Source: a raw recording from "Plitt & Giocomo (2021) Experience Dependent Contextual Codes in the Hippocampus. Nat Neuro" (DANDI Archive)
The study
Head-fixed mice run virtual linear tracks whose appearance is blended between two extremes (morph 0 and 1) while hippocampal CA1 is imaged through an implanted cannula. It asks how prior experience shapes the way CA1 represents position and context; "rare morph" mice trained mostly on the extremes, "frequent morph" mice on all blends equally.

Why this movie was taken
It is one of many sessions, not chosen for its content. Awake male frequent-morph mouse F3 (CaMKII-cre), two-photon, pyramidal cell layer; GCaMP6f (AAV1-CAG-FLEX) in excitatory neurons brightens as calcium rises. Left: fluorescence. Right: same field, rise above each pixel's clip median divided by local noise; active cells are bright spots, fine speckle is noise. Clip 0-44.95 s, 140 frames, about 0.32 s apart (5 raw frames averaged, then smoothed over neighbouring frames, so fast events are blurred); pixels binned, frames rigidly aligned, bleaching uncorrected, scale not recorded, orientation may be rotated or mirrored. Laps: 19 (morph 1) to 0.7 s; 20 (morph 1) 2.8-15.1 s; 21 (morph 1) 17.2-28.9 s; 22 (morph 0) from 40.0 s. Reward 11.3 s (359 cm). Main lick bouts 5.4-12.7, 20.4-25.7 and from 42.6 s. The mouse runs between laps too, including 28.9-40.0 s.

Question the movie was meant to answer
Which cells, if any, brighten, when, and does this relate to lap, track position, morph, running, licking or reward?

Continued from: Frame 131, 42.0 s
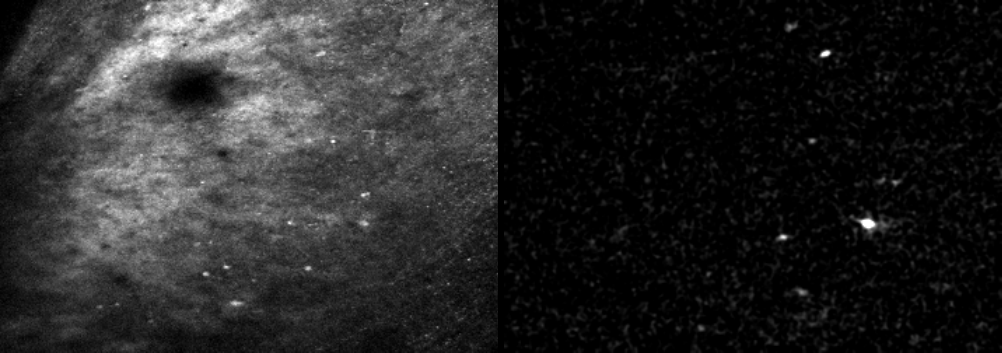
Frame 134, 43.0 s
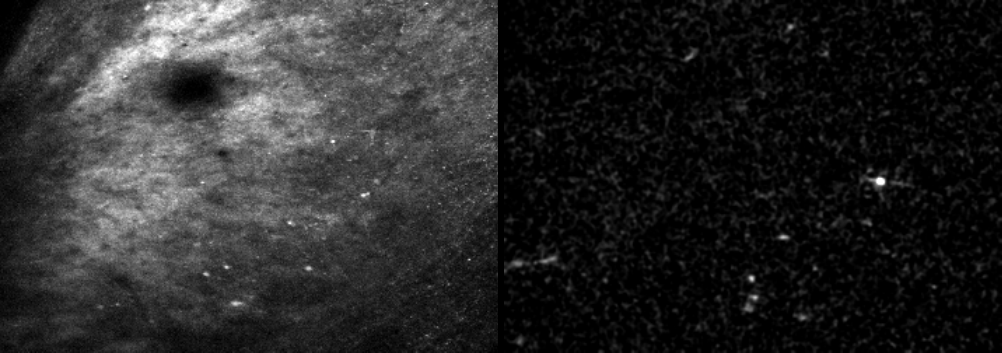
CA1 passes its strongest activity from one cell to a near neighbour as the mouse runs on through lap 22 (morph 0) and starts to lick. The strongest cell shrinks from 42.4 s and is nearly gone by 43.0 s, in raw fluorescence too, probably clearing calcium after its burst. The cell just above it is only weak at 42.4 s, strong by 42.7 s and dominant by 43.0 s, with thin processes on either side that suggest calcium in proximal dendrites.

The long-active upper cell fades over the same second, while the smaller cell to the left peaks at 42.4-42.7 s and then dims. An upper-left structure rises and falls briefly. Left-edge processes and a lower cluster join around 42.7-43.0 s.

The new dominant cell's rise appears to start before licking at 42.6 s, though smoothing blurs onset; the later joiners could follow licking. Licking has begun 2.6-3.2 s into all three laps but at different places, near 155, 196 and 91 cm, so here licking follows time since lap start more closely than position. Neither this dominant cell nor the one before it fired at lick onset in laps 20 or 21, which makes a general lick signal unlikely.

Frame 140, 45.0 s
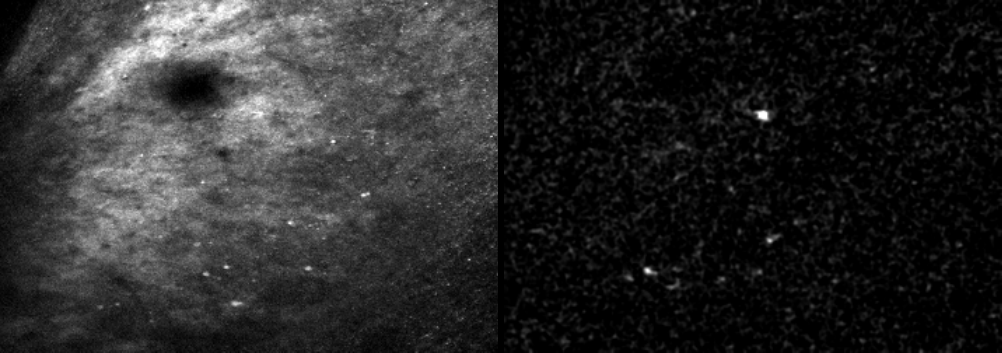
CA1 hands its activity to a new group of cells about 3.5-5 s into lap 22 (morph 0), as the mouse runs and licks. The dominant right-hand cell shrinks by 43.7 s and is almost gone by 44.0 s, so its burst has probably ended and calcium is clearing. The left-edge processes and lower cluster fade over the same period.

A lower-central cell lights by 43.7 s, a lower-left soma with a process by 44.0 s, and an upper-central cell, faint at 44.0 s, surges by 44.3 s. That last cell stays strongest to the end, in raw fluorescence too, suggesting sustained bursting, while the two lower cells weaken. The upper-central cell is the round cell of lap 21 and the lower-left soma was up at 19.4-20.0 s, so morph 0 reuses some morph 1 cells. Both fired then near 135-275 cm and now near 165-210 cm, a rough overlap of place.

These staggered rises during one lick bout argue against a single shared lick signal, and no reward is listed, but position and elapsed time remain inseparable. Other shared cells fired at very different places in lap 22 and the earlier laps. With only part of one morph 0 lap, and little repetition even between the two morph 1 laps, the clip cannot establish remapping.

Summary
CA1 pyramidal cells combine entorhinal and CA3 input under strong inhibition, so only a few burst at once; GCaMP6f reports the resulting calcium. Here a sparse relay ran through the whole clip. Two structures were active as lap 19 ended (0.0 s), then small groups replaced one another, often within a second, through lap 20. One cell stayed raised around reward with two peaks (10.0-14.2 s), and an adjacent elongated pair lit as the lap ended (14.9-15.8 s). Lap 21 recruited a larger group near lick onset (20.7-21.3 s), fell almost silent at 24.3 s as the mouse slowed, and then activated two lower cells (25.5 s). The same elongated pair lit again at the lap's end (28.5-30.1 s). The between-lap gap still recruited cells, several of them already seen on the track (31.4, 35.6, 38.2 s). Lap 22 began with strong early responses, then passed activity to other cells by 45.0 s. Most signals faded quickly, as calcium was probably cleared after bursts.

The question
Partly. Scattered cells clearly brighten at different moments, and many can be recognised again by place and shape. Position: the elongated pair lit at the ends of laps 20 and 21 but not lap 19, so it is the only strong same-place repeat, with elapsed time still an alternative. Most cells did not repeat. Of about 30 strongly active in lap 20, only four were strong again in lap 21, although both were morph 1; another session of this mouse shared more, so the low overlap is not simply poor detection. Several recurring cells fired at different positions or between laps. Running: the number of active cells did not follow speed, and the field was near-silent at 39.8 s during running. Licking: it neither sustains activity (24.3 s) nor is needed (35.6 s). Reward: one sustained response began before delivery and was absent when the mouse slowed and licked past the same place, unrewarded, in lap 21, so it may reflect anticipation of or response to reward. Morph: unanswered. Five seconds of one morph 0 lap reuse some morph 1 cells.

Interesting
1. Cells that fire on the track also fire while the mouse runs between laps (31.4, 35.6, 38.2 s). CA1 might be tracking time or distance, as on treadmills (PMC10712950), or responding to unrecorded visual input. The reuse is clear, its meaning uncertain. Align many gaps to time and distance run, including darkened ones.

2. Two consecutive morph 1 laps used almost different cells. Lap-to-lap unreliability is the simplest explanation; spontaneous switches between representations are known in CA1 (PMC12483510). Reward could also matter, because lap 20 was rewarded and lap 21 was not, and some CA1 cells fire differently on unrewarded laps (PMC12229899). Compare all laps of the session.

3. Several somata brighten with attached processes, as at 10.7 and 20.7 s. Calcium may enter proximal dendrites during strong bursts, which can support new place fields, although large somatic events are often not sufficient (PMC12483510). Confidence is moderate for shared signals, low for plasticity. Image soma and dendrite faster, and test whether such events precede stable fields.

4. A faint tissue-wide rise of about 2% recurs at 8.7, 20.7 and 26.5 s. The tissue's fixed texture does not change at 26.5 s, so neuropil activity is likelier than focus drift, with moderate confidence. Add a calcium-insensitive red marker.

